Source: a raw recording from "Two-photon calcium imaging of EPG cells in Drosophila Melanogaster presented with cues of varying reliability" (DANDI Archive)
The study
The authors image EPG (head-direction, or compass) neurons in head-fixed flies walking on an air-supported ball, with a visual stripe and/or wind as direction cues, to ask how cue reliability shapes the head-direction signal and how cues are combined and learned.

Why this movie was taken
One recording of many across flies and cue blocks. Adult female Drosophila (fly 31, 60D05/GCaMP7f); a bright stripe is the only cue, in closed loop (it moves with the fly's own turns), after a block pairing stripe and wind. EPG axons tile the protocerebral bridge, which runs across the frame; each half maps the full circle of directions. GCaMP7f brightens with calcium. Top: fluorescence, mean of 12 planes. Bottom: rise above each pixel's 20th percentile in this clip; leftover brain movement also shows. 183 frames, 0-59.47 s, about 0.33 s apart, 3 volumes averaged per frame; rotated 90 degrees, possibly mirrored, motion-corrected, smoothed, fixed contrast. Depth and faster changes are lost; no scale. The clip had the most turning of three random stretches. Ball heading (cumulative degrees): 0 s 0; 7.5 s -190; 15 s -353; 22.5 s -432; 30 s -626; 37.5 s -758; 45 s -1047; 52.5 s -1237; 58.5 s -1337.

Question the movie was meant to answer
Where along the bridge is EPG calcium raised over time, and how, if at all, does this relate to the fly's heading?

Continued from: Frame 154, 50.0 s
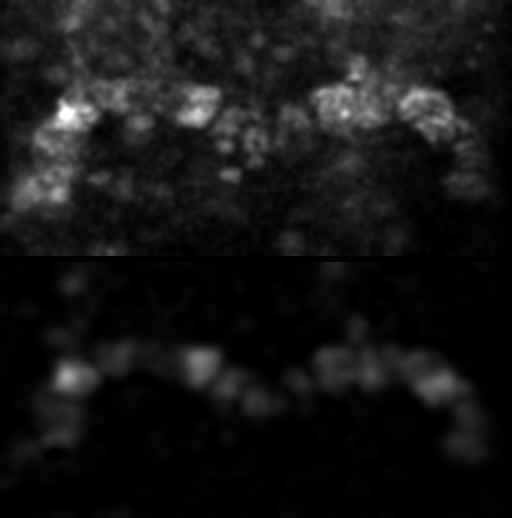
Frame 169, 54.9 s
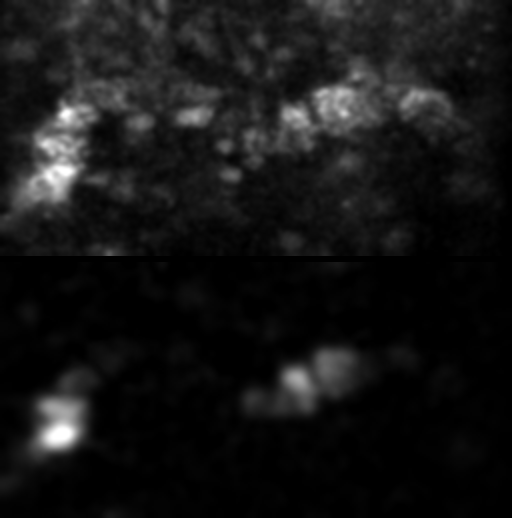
The compass first snaps back to the wrong bearing, then spreads, and finally re-forms the EPG bump at the seam, where it becomes very compact. By 51.0 s the midline peak has nearly vanished, while the first half's outer three glomeruli and the second half's medial ones are active. The third glomerulus never went quiet, so the old bump probably outcompeted the new one. The ball meanwhile turned -99 degrees between 49.5 and 51 s (-1200), so the compass was then about three glomeruli off.

From 51.6 s the fourth glomerulus fills, and by 52.6 s weak calcium lies along almost all of both halves with no clear centre. By 53.6 s the first tip and the second half's midline glomeruli lead, and by 54.2 s they dominate as the rest fades, probably through restored inhibition. By 54.9 s both copies have begun edging inward again.

At 52.5 s (-1237) the compass held no readable bearing, so the prediction could not be met. By 54 s (-1294) the bump stands at the seam, within about one glomerulus of where that heading should place it. The compass thus lost its bearing for two to three seconds during the fastest turning and regained it without slowly retracing the path. If tracking continues, the bump should move about one glomerulus further inward by 58.5 s (-1337).

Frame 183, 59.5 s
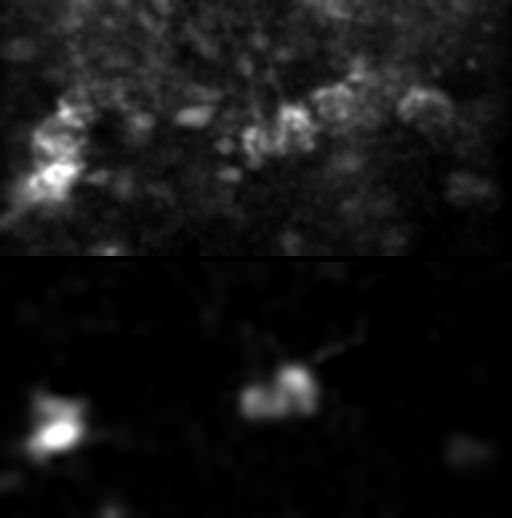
The compass swings inward, then brings the EPG bump back outward to the seam, ending the movie sharp. At 55.5 s calcium is weak and spread over the first half's outer five glomeruli and most of the second half, so the edging inward at 54.9 s was the start of a fast sweep. By 56.5 s the first half's third and fourth glomeruli from the tip lead, with matching middle zones in the second. Both copies then return: the fourth fades by 57.8 s, flickers back at 58.2 s and is gone by 58.8 s, and the third is dark by 59.5 s, as the first tip and the second half's medial glomeruli strengthen. This adjacent handover suggests a turn-driven push back, and the narrowing probably reflects restored inhibition.

The fly makes the same movement: the ball goes from -1294 degrees at 54 s to -1355 at 55.5 s, then back to -1347 at 57 s and -1337 at 58.5 s. The bump swings further than the ball, up to about one glomerulus too far inward, but at 58.5 s it lies close to where heading should place it. Its last outward step comes after the final heading sample.

Across the movie, matched copies, visible laps and recorded turn reversals support negative-turning-inward, but lags and at least one jump-like relocation make this a compass that is repeatedly corrected.

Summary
EPG neurons hold the fly's direction as one calcium bump on the ellipsoid-body ring, copied into each half of the bridge. From other work, recurrent excitation and broad inhibition sustain it, turn-driven PEN input shifts it (PMC5440168) and plastic inhibitory ring neurons anchor it to the stripe (PMC12724720).

Here both copies began mid-to-lateral, spread along the bridge near 5 s and re-formed near the map's seam by 6-8 s. From 9.8 s the bump moved inward in the first half, held its starting zone from 15.4 s, moved on at about 20 s, stalled, and wrapped to the outer tip by 24.5 s: one visible lap. It slipped outward at 31-32 s and relocated across the map at 32.7-33.3 s. From 37.6 to 45.4 s it made a second inward lap, with an overshoot, a hold and a late catch-up. Two sites competed near 50 s, and the bearing was lost until about 53.6 s. A swing inward and back ended with a compact bump at the seam at 59.5 s. Tightening probably reflects inhibition regaining control.

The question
Yes, with lapses. EPG calcium rises in matching zones of both halves, usually compact, and visits the whole map. With heading every 1.5 s, negative turning moves the bump inward in the first half: the bump's angle keeps a consistent offset from heading (concentration 0.67; 0.19 for the opposite sign; 95% of time-shifted controls below 0.52). The median error is about 30 degrees, with 70% of frames within one glomerulus. Small turns out and back (16-18, 27-30, 46-48 and 54-58 s) appear in the bump too, often exaggerated. It fails at about 4-5, 32-33, 44-45 and 49-52 s, with errors over 90 degrees. In another recording of this fly, a fast positive turn of about 250 degrees carried the bump outward by about 200, but that recording as a whole does not settle the sign. Heading between samples is unknown, so lags under a second and the separation of stripe anchoring from turn-driven updating remain untested.

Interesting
1. At 32.7-33.3 s a distant zone grew while the old one faded, with a dark gap in the second half. The ball turned only about -55 degrees, yet the error fell from over 120 degrees to about 25. The stripe may have reset a slipped bump through competition. Moderate to good confidence. Test: faster imaging with full heading, and sudden stripe jumps.

2. Every frame with an error over 90 degrees lay within about 1.5 s of a spread or two-site state (about 5, 33, 45.5 and 49-53 s), and a bump close to heading followed. Inhibition may loosen when stripe and bump disagree, easing correction. Some error estimates fall inside the spread and are unreliable, but at 32.3 and 44-45 s the error came first. Single-frame spreads at 27.1 and 55.5 s had small errors and are probably blurred turns; spread was only weakly related to turning speed. Moderate confidence in the link, low in the cause. Test: relate width to compass error at full volume rate, then perturb Δ7 or ring-neuron inhibition.

3. At the seam the first half's tip far outshone its partner (41.2, 59.5 s), but its resting fluorescence is about 1.6 times higher; relative to baseline the rises are close (2.3 against 1.9, and 2.4 against 2.1). Expression or depth sampling probably explains most of it. Moderate confidence. Test: co-express a static fluorophore and compare ratios per glomerulus.

